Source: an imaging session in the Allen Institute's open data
# Rewarded but not trained: a motor cortex neuron on its first day of moving a water spout

For 19 minutes, a mouse's water depended on one neuron in its motor cortex. Whenever that neuron fired a burst during a trial, a spout stepped toward the mouth. The mouse collected 89 rewards in 116 trials, which looks like control. Yet the neuron fired no more than it had while the animal sat idle, and its idle activity would have earned most of that water. Its one long discharge, 26 seconds at eight times its usual signal, came when the rules demanded silence, and it brought the task to a halt.

The surrounding cells were far from indifferent. About half changed their activity when the mouse drank, and several took up or abandoned a role in drinking partway through. This session shows a cortical circuit at the starting line of learning: strongly organised around licking, and barely registering the event that earned the water.

## The circuit and the task

Layer 2/3 of motor cortex is a network of excitatory pyramidal neurons and local inhibitory cells. It combines sensory and thalamic input with signals from other cortical areas and passes the result to the output neurons of layer 5. A brain-computer interface gives one of its cells a new job. The animal is never told which cell matters, so the brain must discover that from the consequences.

The mouse was a four-month-old female in her first session. Her excitatory neurons carried the calcium indicator jGCaMP8s, which brightens after spikes. A two-photon microscope followed 132 active neurons in primary motor cortex, 155 micrometres below the surface, at 58 frames per second. Activity is given here as the percentage rise in fluorescence above a cell's baseline.

Each trial began with the spout withdrawing and a sound cue. The fluorescence of one chosen cell, the conditioned neuron, then drove the spout forward whenever it exceeded a fixed threshold. If the spout completed its 13 steps within ten seconds, a lick released water. After a reward, the next trial waited until the neuron had fallen quiet. About four minutes of rest were recorded before and after the task, flanked in turn by 19-minute blocks in which a laser stimulated small groups of cells.

Mice can learn this quickly. In a study of the same task, pooling several days per mouse, the conditioned neuron's response rose 2.2-fold on average by the fortieth trial, while most other cells changed little (Daie and colleagues, bioRxiv preprint, 2026). That is the yardstick for what follows.

## The neuron's resting habit paid for most of the water

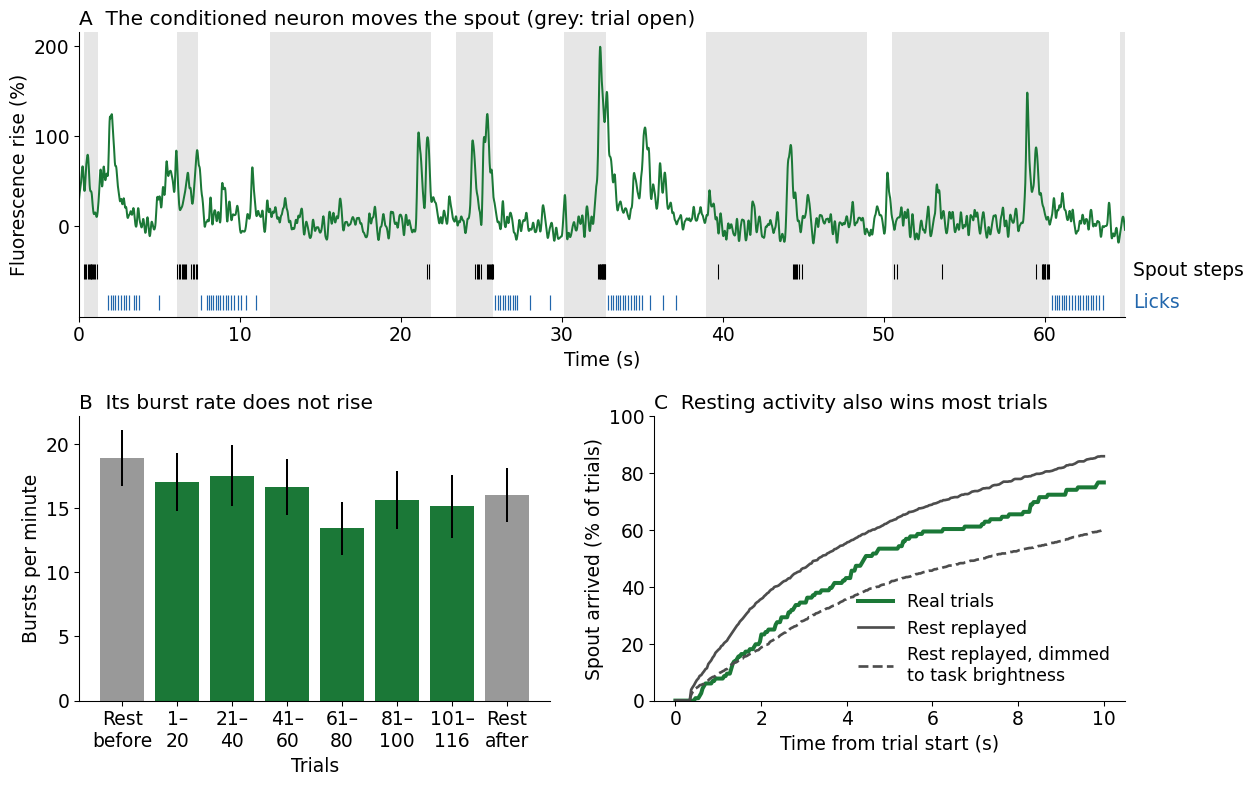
The conditioned neuron fired in brief bursts, raising its fluorescence by about 87% on average. A burst or two was usually enough (panel A). On a typical success, 10 of the spout's 13 steps came in the final second, and the spout arrived 3.4 seconds into the trial.

The bursts never became more frequent. The neuron produced 19 per minute at rest beforehand, 16 during the task (leaving aside the long episode described below) and 16 at rest afterwards. Every block of about twenty trials fell between 13 and 18 (panel B). Its activity during open trials showed no upward trend, over either the first forty trials or the whole session. The mouse won 90% of her first twenty trials and 74% of the rest, a difference within chance. The experimenter noted "some learning", but this cell's activity does not bear that out.

Chance alone would have done well. A simple imitation of the spout controller, which reproduces the outcome of 94% of real trials, wins 86% of the time when fed the neuron's earlier resting activity. It wins 61% when that activity is dimmed to match the cell's lower brightness during the task, and 63% with the later rest matched in the same way. The real score was 77% (panel C), so a modest gain from the task cannot be excluded. The timing of bursts was not clearly useful: the imitation wins 71% with the true trial starts and 67% with arbitrary ones, within the chance range of 63 to 72%.

The neuron's baseline also faded by 8% during the task, so the fixed threshold slowly became harder to reach. Undoing that fade lifts simulated success in the last sixteen trials from 62% to 88%. The late failures therefore need not mean that the animal was giving up.

A likely reason for the lack of learning is that little was demanded. A cell that already delivers water every dozen seconds or so leaves little to gain. That is an interpretation, and inexperience on a first day could serve equally well.

## Its longest discharge stopped the task

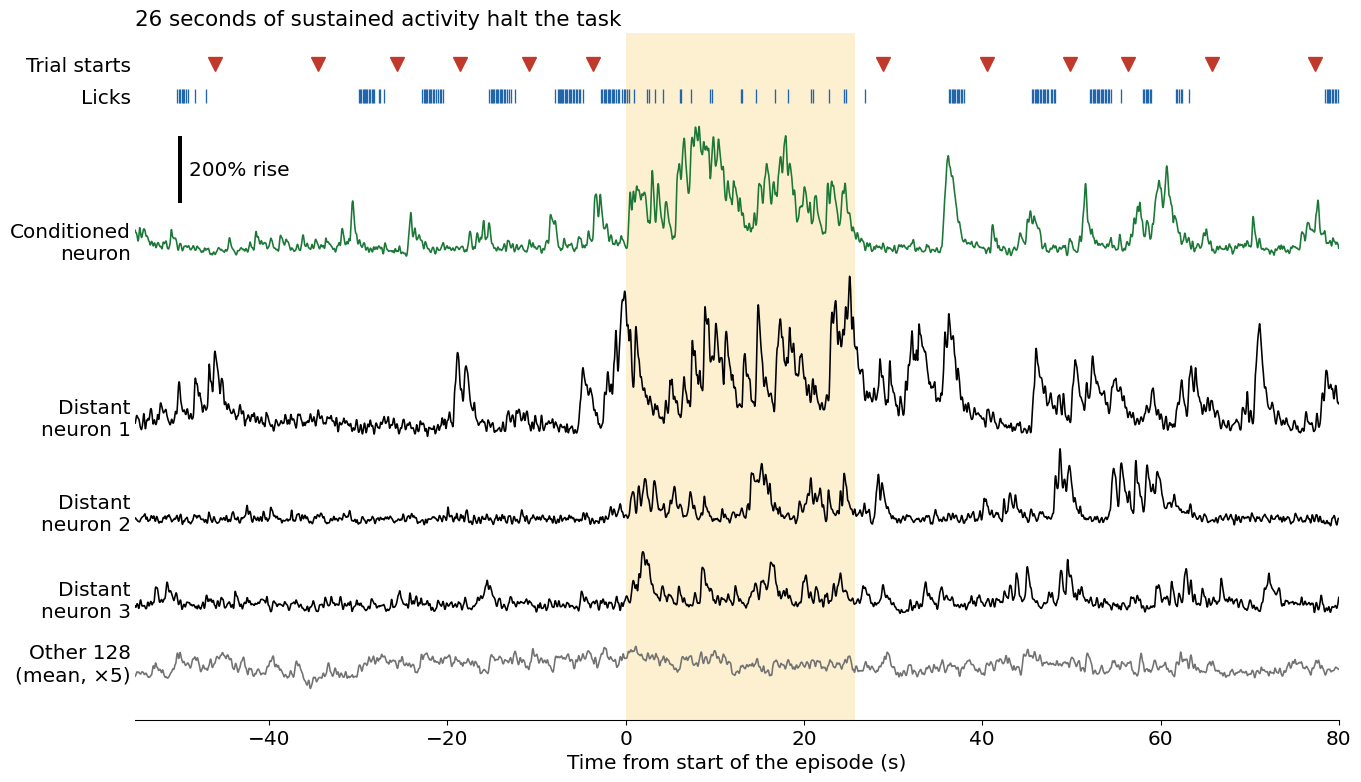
About three seconds after the reward on trial 65, the conditioned neuron began to fire and kept going for 26 seconds. Its fluorescence averaged 177% above baseline, against 21% for the rest of the task, and peaked near 400%. This 2% of the task held 16% of the cell's total signal. Nothing matched it in about 65 minutes of monitoring that day.

Because a new trial required the neuron to be quiet, the gap from reward to next cue stretched from its usual 4.3 seconds to 32. The mouse licked the spout 22 times during the episode and received no further water.

Most of the field did not join in. The typical neuron stayed at its usual level, and so did the neuropil, the mesh of axons and dendrites between cell bodies. The image did not shift sideways until just afterwards. However, three neurons on the far side of the field rose to three to six times their usual activity, each at or near its highest sustained level of the task. Three cells rose this much together in only about 1% of other stretches of equal length. These cells were otherwise unrelated to the conditioned neuron, with correlations of 0.08 or less. Even within the episode, their individual bursts did not closely follow its bursts.

A shared slow rise with separate bursts suggests a sustained input that reached a few scattered cells, perhaps one tied to a held posture. A cause within the conditioned neuron is also possible, since it was unusually bright and heavy indicator loads can disturb cells. It did return to ordinary bursts within about ten seconds of the episode's end. The water valve had been set to open 25% longer five trials earlier, but a single event cannot establish a link.

Whatever the cause, the episode shows that the cell had ample room to fire more. The one time it used that room, the task answered by withholding trials.

## The conditioned neuron acted nearly alone

If the bursts had been part of a widespread movement command, many cells should have fired with them. Few did. Between 1.2 and 0.5 seconds before the spout arrived, as the decisive burst was building, only 4 of the other 131 neurons were reliably more active and 4 less active. About one cell in total would pass that test by chance.

Outside the long episode, no cell's correlation with the conditioned neuron exceeded 0.11. All the others together predicted less than 1% of its moment-to-moment variation. The figure for a typical neuron was 8%, though roughly one cell in five was as hard to predict. Its drive probably came from outside this thin optical slice, which holds only a tiny share of any neuron's inputs.

The immediate consequence of a burst left almost as little trace. Steps of the spout, away from cues and licks, excited only 3 neurons and raised the neuropil signal by 0.7%. The mouse seems to have kept track of the spout, since her rewarded lick came a median of 0.24 seconds after it arrived. But the firing of these cells carried little news of its progress. Any feedback about each step may have gone elsewhere, or been too weak to make them fire.

## The start of a trial reached the circuit without steering it

Trial onset was a stronger event. The whole image was about 2% brighter while a trial was open, a step too abrupt to be calcium. With that discounted, the start of a trial excited about 20 neurons, or 15%, and suppressed about 7. The neuropil brightened by about 3% within a few tenths of a second and was back near its waiting level after about a second. This response did not habituate, averaging 2.6% in both the first and last thirds of the session. It may reflect the sound, the withdrawal of the spout just before it, or the mouse's reaction to either.

The conditioned neuron received at most a nudge, about 5% against the 87% of a burst, and the nudge did not clearly grow. Its weak response may be by design, since Daie and colleagues chose conditioned neurons that responded little at trial start. Population activity just before or just after the cue predicted success no better than chance.

History mattered little. Success followed 76% of successes and 77% of failures. Cue responses looked larger after a rewarded trial, but the difference was unreliable when cells were chosen on one set of trials and measured on another (p = 0.11).

In the study by Daie and colleagues, learning rerouted activity present before the trial toward the cells that drive the conditioned neuron. Here a dependable start signal existed, but it never came to drive that neuron.

## Drinking split the circuit in two

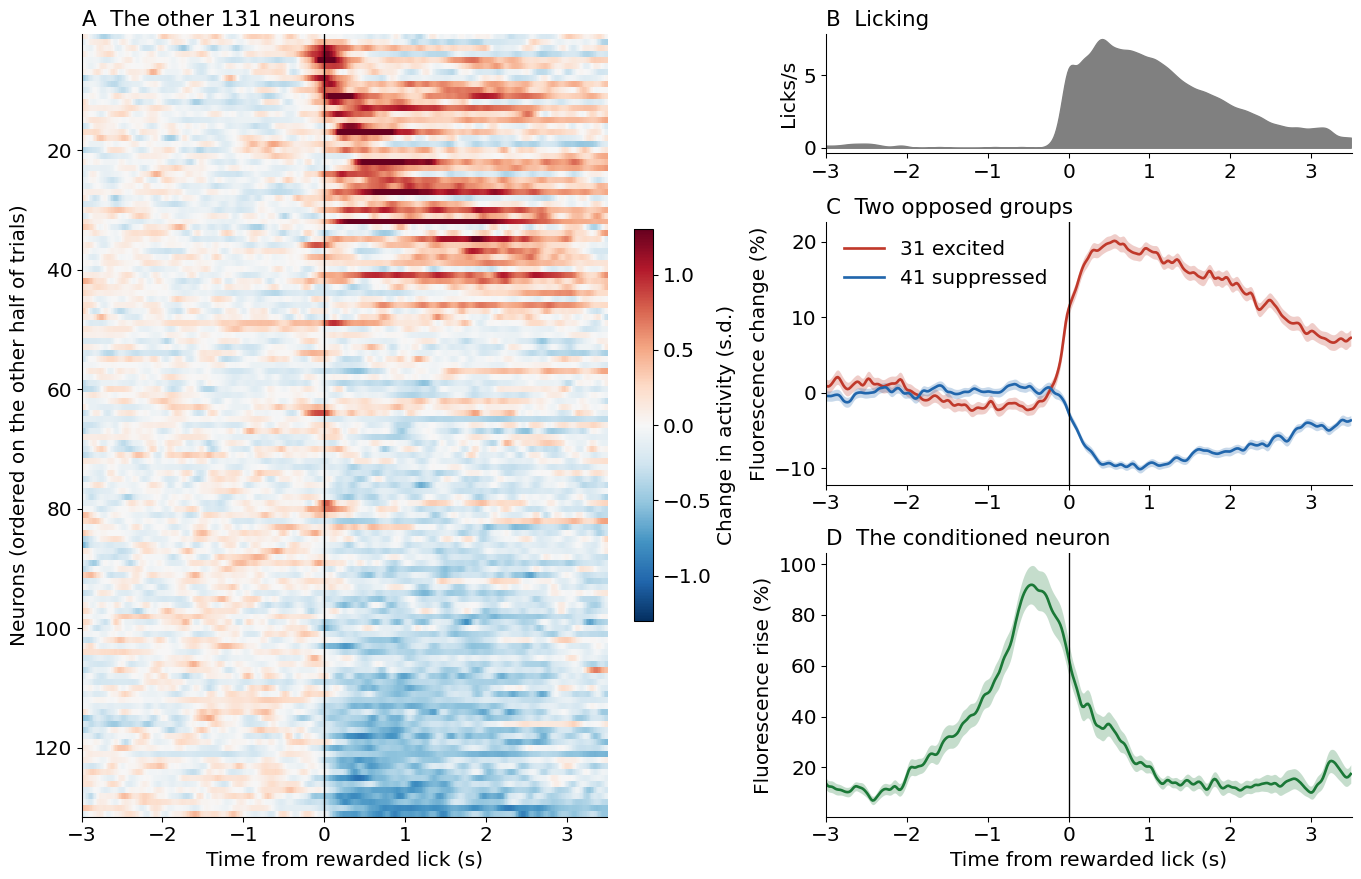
When the mouse began to drink, at six to seven licks per second, 31 neurons (24%) became more active and 41 (31%) became less active. Distinct calcium events doubled in the first group, from 4.5 to 9.5 per minute. In the second they more than halved, from 6.1 to 2.7. The excited cells changed their fluorescence by about twice as much as the suppressed ones (panel C). The neuropil brightened by nearly 5% around the first lick, more than at the cue, and then fell back as drinking continued.

The balance between the groups tipped on 88 of 89 rewards, including the very first, so it did not have to be learned in this session. All 44 strongly modulated cells picked from half of the trials kept their direction in the other half. Licking does jolt the brain, but discounting measured image movement and the brightness step still leaves about 30 cells in each group.

The split seems to follow licking more than water. On ten occasions the mouse made a run of three or more licks that brought no new water. Over the first second, the excited group rose as much as it did with a reward, 20% against 21%. The suppressed group fell by about 5%, against 8%.

The conditioned neuron sided with the suppressed group. Its peak before the reward (panel D) is guaranteed by the task, but the lull afterwards is not. It burst 19 times per minute during open trials and only 7 times per minute in the first two seconds of drinking. Simple fatigue is unlikely, because at the same delay after unrewarded bursts it fired about twice as often.

One plausible mechanism is that input related to the mouth excites some pyramidal cells and recruits inhibitory neurons that quieten the others. Another is that the mouse stills her body to drink, removing the drive to cells concerned with other movements. The two groups were not permanent opponents, being uncorrelated in the earlier rest period (r = 0.05) and only mildly opposed in the later one (r = −0.27). Inhibitory cells were not visible, so the question stays open.

## Cells entered the drinking bout in a set order

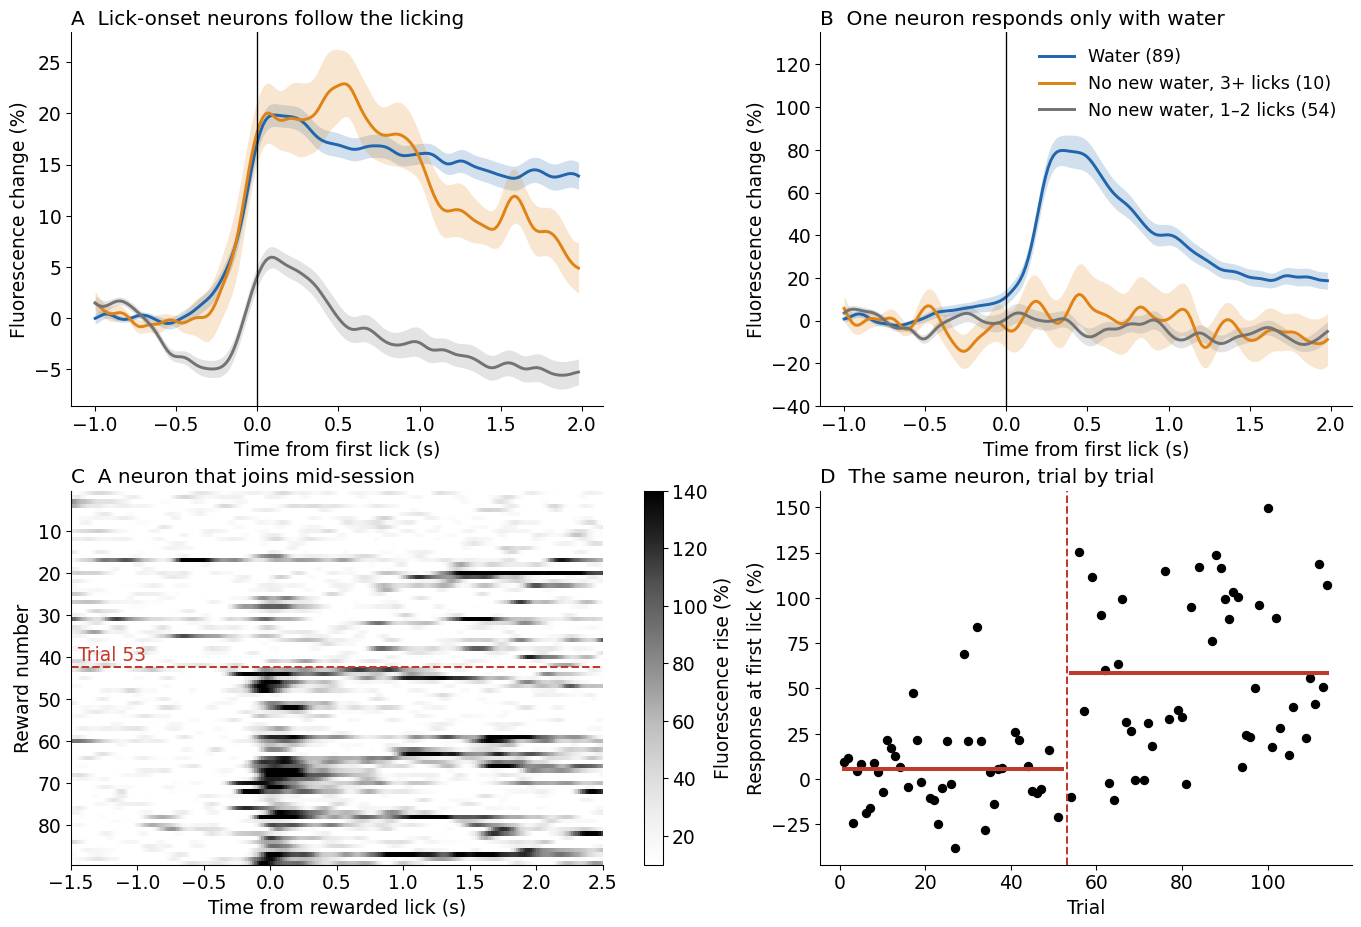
Forty neurons were excited at the start of licking, during drinking, or both. They came on within about a second of one another, reaching half their response between 0.3 seconds before the tongue touched the spout and 0.8 seconds after. This order repeated between alternate trials, with a rank correlation of 0.8. Sixteen of the 40 peaked within 0.2 seconds of first contact. About half had later, broader peaks, up to 2.8 seconds into the bout, whose order was not dependable (rank correlation 0.3).

The 29 cells active around first contact belonged to the action. On 17 trials when the mouse was slow to lick, they did nothing as the spout arrived (0.4%) and rose by 14% when she finally licked. A stray lick or two raised them by only 4%, but a run of licks raised them by 18% whether or not it brought water (panel A).

Only one cell clearly distinguished the outcome. It reached half its peak 0.17 seconds after contact and rose by 72% on rewarded bouts, but hardly at all on unrewarded ones, even the longer runs (panel B). It could be responding to water, to swallowing or to the valve's click, so it cannot be called a pure reward cell.

The order probably follows the act itself: preparing and extending the tongue, meeting water, then sustained lapping and swallowing. The cells need not be exciting one another in a chain.

## Some cells changed their role mid-session

The clearest lasting change of the session occurred in a neuron that had no control over the spout. It responded at the first lick on just 3 of the first 42 rewards, then on 29 of the remaining 47. Its average response jumped from 4% to 59% (panels C and D above).

The change dates to about trial 53. On that trial the spout fell one step short, the mouse licked it without getting water, and the neuron produced a large calcium event around those licks. From then on it often fired as licking began, with or without reward.

The cell had not simply drifted into focus. It had produced equally large events earlier at other moments, and its baseline brightness changed by only 4%. The jump came before the tissue began to shift noticeably, and it was just as large on trials with a steady image, from 5% to 60%.

It was the most striking of several. Ten of the 40 excited cells changed their response over the session, abruptly or gradually, more than shuffled trial orders allow. Six of these changes held up on steady-image trials, most of them gains. The broad pattern of excitation and suppression survived, correlating at 0.75 between the session's halves, but that is below the 0.92 between alternate trials.

In the hippocampus, one large dendritic event can give a neuron a lasting new response, a process called behavioural timescale synaptic plasticity. It has been reported for odours as well as places (Nature Communications, 2026, PMC13247236). The sudden recruitment here resembles that, but the resemblance is only a guess at mechanism. The earlier large events brought no comparable change.

A change in behaviour is at least as likely. A second, distant cell gained a lick response at the same trial, which hints at a shared cause. The switch fell in a bad patch, with 7 failures in 13 trials and four unusually short drinking bouts, and the water drops became larger soon after, at trial 60. Across the switch, lick latency and contact time were similar, and the interval between licks shortened by only 3 milliseconds. But the mouse may have altered her posture or the aim of her tongue, and neurons in the tongue and jaw region of motor cortex are known to encode lick direction (Mayrhofer and colleagues, Neuron, 2019).

## What this session adds

These observations come from one plane in one mouse on one day, without measurements of pupil, limbs or face. Arousal and unseen movements may account for part of any response. Within those limits, they show what a learning circuit starts with. About one in seven of its active cells already mark the start of a trial and about half mark drinking, while very few mark the burst or the spout steps that link the two. Responses in the circuit could change within minutes, and the conditioned neuron could fire far more than it usually did. Even so, 89 rewards did not raise that neuron's firing. Pairing a cell's bursts with water was not sufficient here, perhaps because the water was coming anyway.

